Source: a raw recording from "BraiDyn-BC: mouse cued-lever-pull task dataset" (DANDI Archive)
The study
The collection pairs wide-field calcium imaging of the dorsal cortex with behavioural measurements while 25 water-restricted, head-fixed mice learn, over 15 sessions, to pull a lever with the right forelimb within 1 s of a tone for water.

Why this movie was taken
It is one excerpt of many, not chosen for its content, from training day 1 of female mouse VG1-GC#129 (VGluT1-Cre::Ai162, 153 days old), awake. GCaMP6s in excitatory neurons is imaged through the intact skull and reports population activity, not single cells. Olfactory bulbs at top, visual cortex at bottom, left hemisphere on the left. Left panel: blue-excited fluorescence, fixed contrast. Right panel: blue minus violet (calcium-insensitive) dF/F, against each pixel's 25th percentile in the clip, from -5.5% (black) to +22.3% (white); some blood-flow signal remains on vessels. Each frame averages 9 raw frames (about 0.3 s), so faster events blur; 0 to 59.4 s. Spatial scale not recorded. Tones (0.2 s): 3.8, 14.2, 36.5 s (successful pulls); 25.8, 31.6, 43.0 s (missed). Water: 3.9, 14.6, 36.8 s. Pulls and licks also occur outside rewarded trials.

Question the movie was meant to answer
How does activity across the dorsal cortex relate in time and place to tones, lever pulls, licking, water and body movement early in training?

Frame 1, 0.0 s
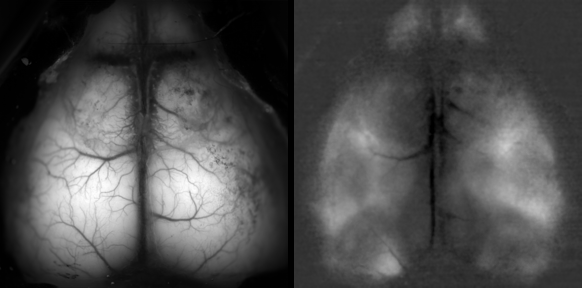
Excitatory neurons across the mouse dorsal cortex carry GCaMP6s, whose fluorescence rises when spiking and synaptic input let calcium in and then decays over roughly a second, so each region reports the summed activity of many cells, with a large share from superficial layers and neuropil. From front to back lie the olfactory bulbs, frontal motor areas, somatosensory cortex laterally, retrosplenial cortex along the midline and visual cortex. Thalamic input, callosal links between hemispheres and arousal-related neuromodulators normally coordinate these areas. The recording will test how a tone, a right-forelimb pull (expected to engage left forelimb motor and sensory cortex most), licking and water recruit them in a novice animal.

No tone has sounded yet, but the cortex is not silent. Lateral cortex, probably including somatosensory areas, sits above its clip baseline in both hemispheres, with focal peaks and a band bordering visual cortex; a posterior patch on the left and both bulbs are also raised. Medial frontal and retrosplenial cortex stay near baseline. This roughly bilateral pattern fits spontaneous activity or sensory feedback from whisking, licking or posture, though one frame cannot separate them. The dark midline sinus and its tributaries reflect residual blood signal, not neuronal inhibition.

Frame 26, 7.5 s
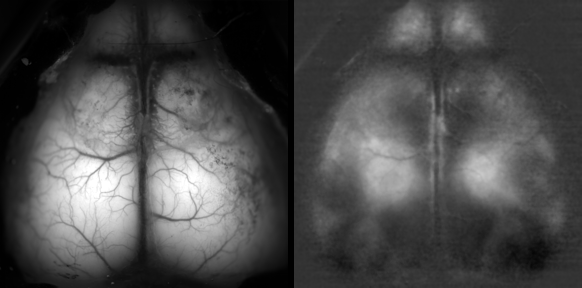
Cortical activity switches from a visual-retrosplenial-frontal pattern to a body-sensory pattern as the mouse starts to lick and pull. After a near-baseline lull at 1.2 s, visual, retrosplenial and medial frontal neurons fire a brief burst together at 2.1 s. Visual activity is gone by 2.7 s while the midline stays active, then both rise strongly by 3.3–3.6 s, with hindlimb-trunk cortex and the bulbs low. This build-up starts before the 3.8 s tone, so the tone cannot have triggered it. It leads into licking, recorded from 3.6 s, so movement preparation or arousal is likely, though visual input is possible.

Anterolateral bands, probably mouth cortex, and lateral frontal cortex rise with licking at 3.6–3.9 s, before water could act. The pull began with the tone, too soon for a reaction, so it may have coincided by chance. By 5.1 s visual and retrosplenial activity has collapsed and paired patches, probably hindlimb-trunk somatosensory cortex, are active. The right patch peaks near 6.0–6.3 s while the lever is held, and limb cortex just in front becomes stronger on the left at 6.9–7.5 s, around another pull, as right-forelimb feedback predicts. The bulbs recover, perhaps with sniffing. The sinus reverses from dark to bright and fades, as expected of residual blood signal.

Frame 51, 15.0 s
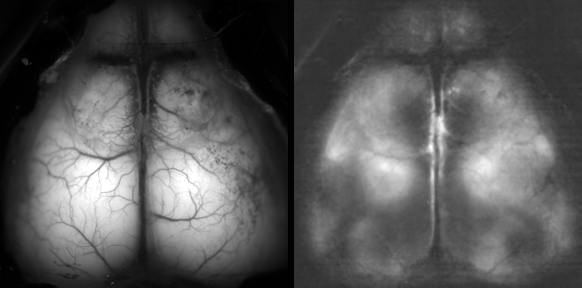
Body-sensory cortex responds weakly to one brief movement, then strongly to a licking bout that starts before the tone. The paired hindlimb-trunk patches fall sharply by 8.7 s and dip below their surroundings at 9.9 s, while retrosplenial and medial visual neurons rise modestly. A lick and a brief pull recorded at 10.1–10.3 s are followed by a weak return of the patches and anterolateral bands, strongest near 10.8 s and largely gone by 11.7 s. Visual activity persists through 12.6 s with no lick or pull recorded.

Licking begins at 13.1 s. Retrosplenial neurons rise at about that moment, and by 13.8 s neurons across most of both hemispheres have risen, before the 14.2 s tone, so the tone did not start this. Licking, or the arousal that came with it, is the likelier cause. At 15.0 s, after the pull and water at 14.6 s, the somatosensory patches and anterolateral spots, perhaps mouth areas driven by licking, sharpen while visual cortex fades. The near-symmetry argues against right-forelimb feedback alone. The sinus again turns from dark to bright, so blood signal may add to the broad rise.

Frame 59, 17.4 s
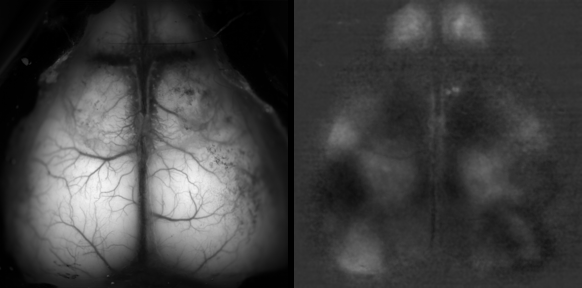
The body-sensory state outlasts the reward by nearly two seconds, then shuts down across most of the cortex. The paired hindlimb-trunk patches are strongest near 15.3 s and stay high through 16.5 s, longer than the roughly one-second calcium decay would allow after a single brief input. The lever was held until 16.2 s and licks were recorded until 16.1 s, so continuing movement probably kept these neurons firing. By 17.4 s both have faded steeply, the right more slowly, as expected if that drive stopped and calcium was cleared. The mouth-related spots linger, especially on the left, after the last recorded lick, so slow calcium decay or unrecorded mouth movement could explain them.

The shutdown is not uniform. The bulbs brighten as the cortex dims, which fits renewed sniffing and argues against a global loss of signal. A left posterior visual patch outlasts its right counterpart, suggesting local or one-sided input. Left lateral cortex, probably whisker-related, drops below baseline, consistent with reduced whisker drive, although imperfect blood correction could contribute. The sinus signal fades too, so part of the broad decline may be vascular.

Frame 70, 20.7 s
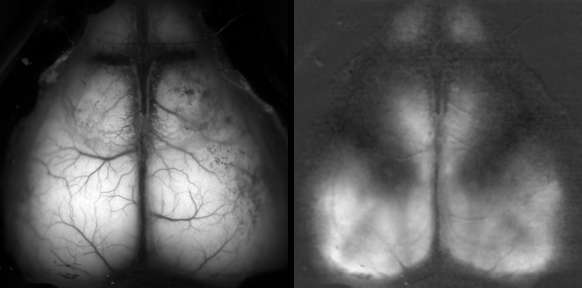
The cortex swings through a second body-sensory bout into a strong visual-retrosplenial-frontal activation, with no tone or water to drive either. After near-baseline activity at 18.0 s, the paired hindlimb-trunk patches and anterolateral bands rise together, peak near 18.9–19.2 s and are largely gone by 20.1 s. A lick and a brief lever pull are recorded at 18.4–18.9 s, so self-initiated mouth and forelimb movement probably caused this.

Posterior visual cortex, first active mainly on the left, becomes bilateral by 19.2 s and outlasts the patches. Between 20.1 and 20.7 s neurons across visual, retrosplenial and medial frontal cortex then activate steeply, while hindlimb-trunk and lateral frontal areas stay low. These active areas are known to be interconnected, so a network event or arousal shift is likely, though visual input could contribute. The speed and areal pattern favour neurons over blood flow.

Licking is recorded from 20.8 s, about when this event peaks. As at 3.6 s, the visual-midline surge therefore arises without a tone and coincides with the start of a licking bout.

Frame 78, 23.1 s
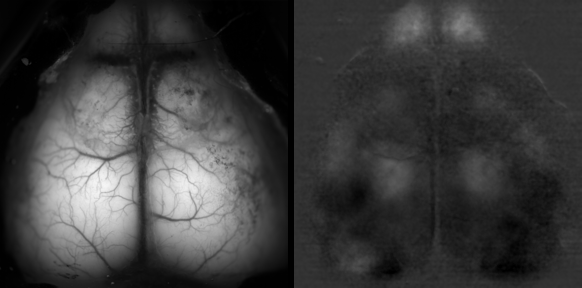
The cortex swaps its visual-retrosplenial-frontal event for another body-sensory bout, again without tone or water but during recorded movement. The first event loses much of its signal by 21.0 s, unusually quickly for GCaMP6s, so firing probably stopped abruptly, though a blood-flow contribution cannot be excluded. Licks run from 20.8 to 21.9 s and a brief pull follows at 21.7 s. By 21.6 s the paired hindlimb-trunk patches and anterolateral bands are rising. The bands are bright by 21.9 s and the patches are strongest near 22.2 s, when visual cortex also rises, more on the right. Medial frontal and probable whisker cortex stay comparatively low, which fits trunk, limb and mouth drive rather than general excitation.

The wider activity falls by 22.8 s, while the patches hold until then and fade by 23.1 s, about a second after the last recorded lick and pull, suggesting that body feedback outlasts the rest. The bulbs dip near 21.9 s and recover, perhaps reflecting changed sniffing. This repeats the 3.6–5.1 s sequence, with licking common to both and reward absent here.

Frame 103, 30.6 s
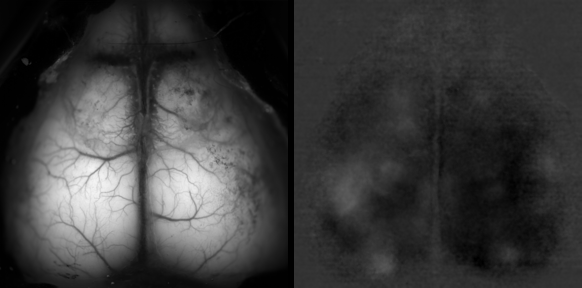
Cortical activity runs through a small licking bout, a left-sided visual surge and a deep somatosensory trough, then a large movement bout after the missed 25.8 s tone. Frontal and retrosplenial neurons are jointly active at 24.3 s, as brief licking begins (24.2–24.6 s). The hindlimb-trunk patches follow at 24.6–25.2 s, more on the right. By 25.5 s visual activity is rising, and at 25.8 s it surges almost only on the left. The rise precedes the tone, so the tone did not start it, though it may have added to the peak.

At 27.0 s lateral frontal and somatosensory cortex lie far below baseline in both hemispheres, while retrosplenial and medial visual areas are spared. No lick or pull is recorded and body movement is minimal, so body-sensory drive was probably withdrawn, though incomplete blood correction could deepen the dip. Retrosplenial and medial frontal neurons rise again at 27.6 s as the mouse licks and pulls, unrewarded and too late for the tone. Limb, mouth and lateral frontal areas are strong by 28.2–28.5 s, with a sharper left forelimb focus at the end that fits the right-forelimb pull. Neither reward nor prompt response to a tone is required for this state.

By 29.4 s most activity has gone, and after a small limb rebound at 30.0 s only weak foci remain at 30.6 s, including probable left whisker cortex.

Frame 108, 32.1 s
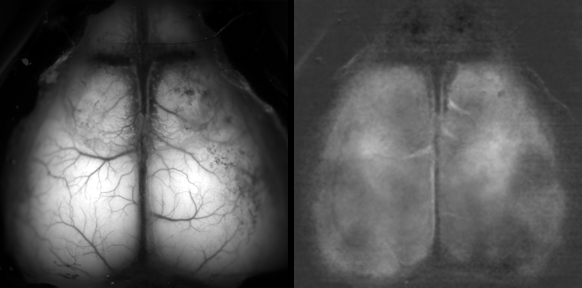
The cortex passes from a whisker-frontal pattern through a midline network into broad activation around the missed 31.6 s tone. At 30.9 s probable whisker cortex, stronger on the left, frontal spots and lateral visual foci are active, suggesting whisking. By 31.2 s medial frontal and retrosplenial neurons rise together along the midline and stay active at 31.5 s, while the whisker foci fade, visual cortex stays near baseline and hindlimb-trunk cortex stays deeply low. This network begins before the tone, so the tone did not start it.

By 31.8 s activity spreads over most of both hemispheres and fills the somatosensory trough; by 32.1 s central somatosensory cortex is strongest. Licking is recorded from 31.8 s, only 0.2 s after the tone, so the tone may have prompted it, but no lever pull followed. The broad rise therefore fits licking, tone-evoked arousal or both, and similar switches occurred without tones. The brightening along sinus and veins probably reflects residual blood signal, which could add to the rise; the cortex itself hardly shifted. The bulbs darken from 30.9 s, before the tone, perhaps with altered sniffing.

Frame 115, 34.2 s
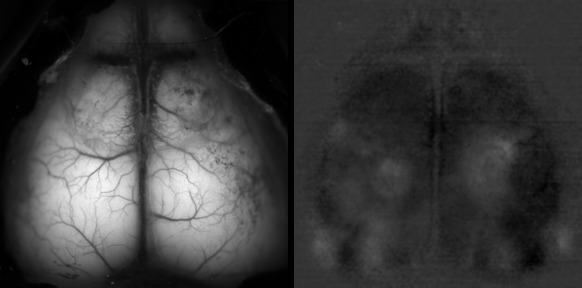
The right hemisphere's limb-trunk somatosensory cortex fires far more strongly than its left counterpart, making this the most one-sided body-sensory bout so far. Its neurons rise steeply at 32.4 s and are near saturation at 32.7–33.0 s, extending forward into probable forelimb cortex. The mouse licks from 31.8 to 32.5 s without pulling the lever, but licking alone should drive both sides alike. Because body input crosses, movement or touch of the left limbs probably adds to it, the opposite of what a right-forelimb pull should favour, and fits the missed trial. The vessel-edge brightening fades as the patch peaks, so blood signal there cannot explain it. The peak, about 1.1–1.4 s after the tone and 0.9–1.2 s after licking began, fits movement feedback better than direct auditory drive; whether the tone prompted the movement remains open.

Right visual cortex joins by 33.0 s, and the bulbs turn from dark to bright. Most cortex has shut down by 33.6 s, while both patches and a left anterolateral, possibly mouth, focus outlast it. At 34.2 s only weak remnants remain, with frontal and lateral cortex below baseline, consistent with withdrawn drive, though residual blood signal may contribute.

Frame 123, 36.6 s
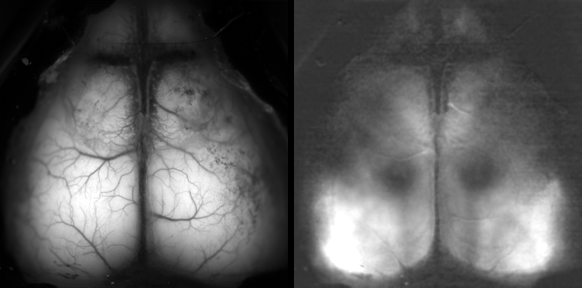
Visual cortex swings from a deep trough into two strong surges, the second coinciding with the 36.5 s tone and the start of licking. The body-sensory patches briefly re-strengthen at 34.5–34.8 s, more on the right, with no lick or pull recorded, while visual signal falls far below baseline by 35.1 s. By 35.4 s visual neurons are strongly active, more on the left, with retrosplenial and medial frontal neurons rising and hindlimb-trunk cortex low. Such an abrupt, areally patterned reversal suggests synchronous firing after reduced drive, probably a spontaneous network shift, though visual input is possible. It precedes the tone by about a second.

Visual activity weakens by 36.0 s as limb cortex rises modestly on both sides. It then reaches near saturation bilaterally at 36.6 s, and medial frontal, retrosplenial and probable whisker cortex jump with it. The tone may have boosted this second surge, but similar events arose without tones, and licking and the pull are recorded from 36.7 s, within one frame. No distinct left forelimb focus appears yet, perhaps because pull feedback has not built up.

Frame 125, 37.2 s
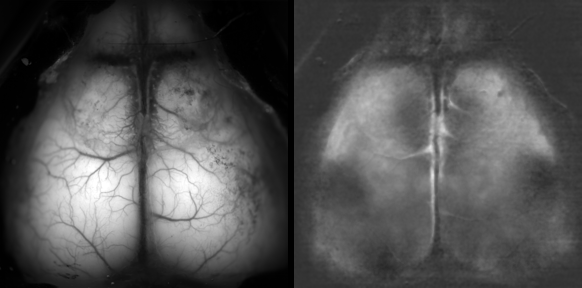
The cortex switches from visual-retrosplenial activity to a lateral frontal and mouth-forelimb pattern as the mouse licks, pulls successfully and receives water at 36.8 s. Visual neurons fall from near saturation at 36.6 s to about half by 36.9 s and near baseline by 37.2 s, while medial frontal cortex dims. This is faster than GCaMP6s normally clears, so firing probably stopped abruptly, with blood flow perhaps adding to the drop; bright sinus and vein edges support a vascular contribution.

Lateral frontal neurons rise on both sides by 36.9 s, and anterolateral bands, probably mouth and forelimb sensorimotor cortex, strengthen by 37.2 s. Licking, recorded from 36.7 s, fits this symmetry better than the brief right-forelimb pull at the same time, since no separate left forelimb focus stands out. Licking began just before the water, but the 0.3 s averaging cannot show whether the cortical rise did too. Hindlimb-trunk cortex only refills its trough and probable whisker cortex stays low, so this is not uniform arousal.

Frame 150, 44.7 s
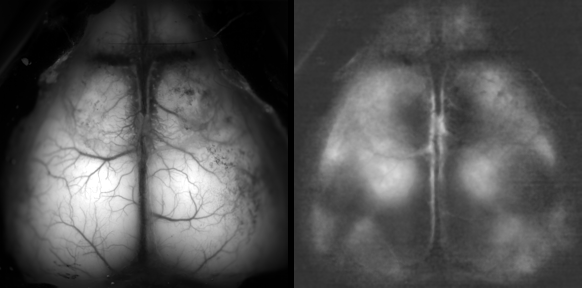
The cortex completes a post-reward body-sensory bout, shuts down, then runs through a similar sequence around the missed 43.0 s tone. The paired hindlimb-trunk patches are strong by 38.1–38.4 s, especially on the right, and still high at 39.6 s. Licks continue to 39.2 s and recorded body movement is the highest of the clip, so continuing movement probably drives them, while bright bulbs suggest sniffing. At 40.8 s most activity is gone and posterior cortex lies far below baseline, though a left mouth-related focus lingers.

At 42.3 s visual cortex, strongest on the left, is active with retrosplenial and medial frontal cortex, before the tone. This has collapsed by 43.5 s, and a compact left focus, probably forelimb sensorimotor cortex, stands out without a right counterpart. It first shows at 43.2 s, when licking starts, more than a second before any recorded pull (44.5 s). Right-forelimb movement or touch too small to move the lever fits, as does preparation. The focus then merges into wider activity as both patches and the anterolateral bands strengthen, but left limb cortex stays stronger than right through 44.7 s. Because licking recurs here without water, the bands do not require reward, though they may still reflect licking.

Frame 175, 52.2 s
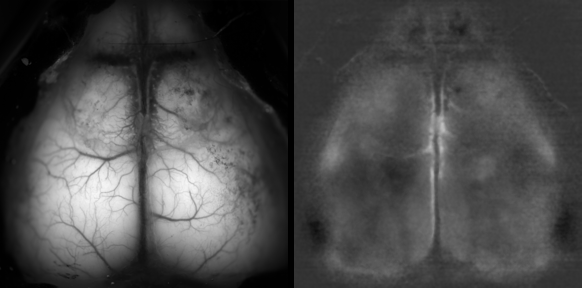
The body-sensory bout after the missed tone peaks, contracts and gives way to visual and then lateral somatosensory activity, with no further tone or water. The paired hindlimb-trunk patches are jointly strongest at 45.9–46.2 s, while the lever is held (44.5–46.7 s). By 47.1 s frontal activity has dropped and the bulbs peak, probably with sniffing, while the patches stay raised and the right one spreads laterally toward probable whisker cortex. The bright sinus edges have vanished by then, so blood signal cannot explain the patches.

Visual cortex is strongest at 47.4–48.3 s as the patches fade and the midline stays low, so visual neurons can be engaged without that network. After a brief pull at 48.3–48.6 s, limb and whisker somatosensory cortex rises moderately on both sides at 48.9–50.7 s beside continuing visual activity, so visual cortex is not acting alone.

All of this fades by 51.3 s. Visual, retrosplenial and medial frontal neurons then burst together at 51.6 s, stronger on the left in visual cortex, and the midline peaks at 51.9 s as a lick and pull begin. At 52.2 s visual activity has dropped and the anterolateral bands reappear without strong hindlimb-trunk activity, as mouth and forelimb movement predict. Bright sinus edges return, so blood flow may contribute. Posterolateral cortex falls below baseline on both sides; reduced firing or imperfect blood correction could explain this.

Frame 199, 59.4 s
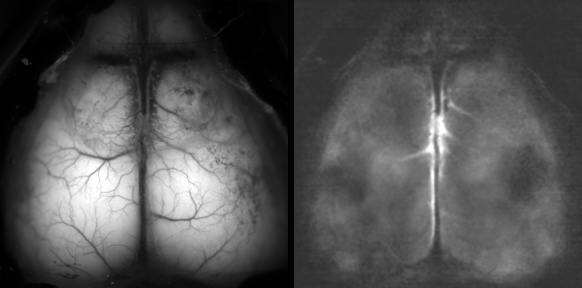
The cortex repeats its alternation between midline-visual and body-sensory states with no tone or water, so task events are not needed to drive this cycle. By 53.4 s signal falls across both hemispheres, deepest in probable whisker cortex, after the pull and licking stopped, perhaps because movement-related drive was withdrawn, though imperfect blood correction may deepen the trough. Retrosplenial neurons recover first at 54.6 s while posterolateral and medial frontal cortex are still low. At 55.2 s visual and medial frontal neurons join in a strong burst, and hindlimb-trunk cortex stays low. By 55.8 s the burst is fading. This order suggests recruitment spreading from the midline, over a second before the next recorded pull.

That pull comes at 56.5–56.8 s without licks. At 57.0 s visual activity is gone and anterolateral and limb-trunk areas are active, with the anterolateral area stronger on the left, as right-forelimb feedback predicts. At 58.2 s left whisker and right visual cortex stand out weakly, so local inputs can break the bilateral symmetry.

The diffuse rise at 59.1–59.4 s, with weak body-sensory patches, coincides with another pull. It is less certain as neuronal activity because sinus and vein edges are very bright, so blood signal probably contributes.

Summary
The dorsal cortex of this novice mouse alternated between two loosely defined states. In one, visual, retrosplenial and often medial frontal neurons were active while hindlimb-trunk somatosensory cortex was low (2.1, 3.3–3.6, 20.7, 35.4, 42.3, 51.6, 55.2 s). In the other, paired hindlimb-trunk patches and anterolateral, probably mouth-forelimb, bands were active (5.1–7.5, 15.3–16.5, 19.2, 22.2, 28.2, 32.7, 38.4–39.6, 44.7–47.1 s).

The second state tracked recorded licking and pulling, lagging them by about 0.6–0.9 s, so limb, trunk and mouth drive probably sustained it, and its withdrawal would leave the troughs at 27.0 and 53.4 s. In other mice, tongue, whisker and hindlimb movement also maps onto limb, facial and frontal cortex (PMC7332290). Most patterns were nearly bilateral, as licking, whole-body movement or callosal coupling would predict. Exceptions were right limb-trunk activity at 32.7–33.0 s, left visual cortex at 25.8 s and left forelimb foci at 28.5 and 43.5 s. The final diffuse rise (59.4 s) coincides with a pull but is uncertain because of strong vessel signal.

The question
Movement explains more of this clip than tones or reward. Body-sensory activity accompanied all three rewards (5.1–7.5, 15.0–16.5, 38.4–39.6 s), but mouth and lateral frontal areas rose with licking before the first two water drops, and similar bouts followed unrewarded licks or pulls (19.2, 22.2, 28.2, 32.7, 44.7 s). Visual or midline activity often began before the tone (2.1–3.6, 13.2, 31.2, 35.4, 42.3 s). Lateral frontal and mouth areas tended to rise after tones, but licking began 0.2 s after three of the four tones that found the mouse not licking. A sound response cannot be separated from this licking, which the tone may have prompted. No successful trial produced a distinct left forelimb focus at its cued pull; left limb cortex did exceed right around the 7.0 s pull, and the clearest foci came in missed trials (28.5, 43.5 s), the second before any recorded pull. Averaging over 0.3 s blurs the order of pull, tone and water. One early session cannot show learning.

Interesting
1. Retrosplenial surges clustered at movement onset: nine of twelve peaked within about 0.3 s of the start of a lick or pull bout, and body-sensory cortex peaked later. The same order appeared in this mouse a day later and in a second mouse, but was not significant in a day-4 clip with frequent, long pulls. I am fairly sure of the association, but surges at 35.7, 42.3 and 55.2 s came about a second or more earlier, so preparation, arousal and undetected movement remain open. Widespread cortical activity is known to precede self-initiated pulls (PMC9671502). Video of face and paws, pupil size and sessions in darkness would test this.

2. The olfactory bulbs kept their own timing: low around movement onset and highest about 1.5 s later, so they were bright as cortex quieted (17.4 s) and dark during broad activation (32.1 s). Sniffing could drive this, and I am moderately sure the signals dissociate. Recording respiration, with a calcium-insensitive fluorophore control, would separate sniffing from blood or motion.

3. The midline network and visual cortex can act separately: retrosplenial neurons were active with visual cortex near or below baseline at 24.3, 31.2–31.5 and 54.6 s, and visual cortex was active with a quiet midline at 47.4–48.3 s. Midline recruitment may therefore be separable from visual drive. My confidence is moderate, because the signal lies beside the sinus. Unaveraged frames, lag analysis across events and retrosplenial silencing would test it.

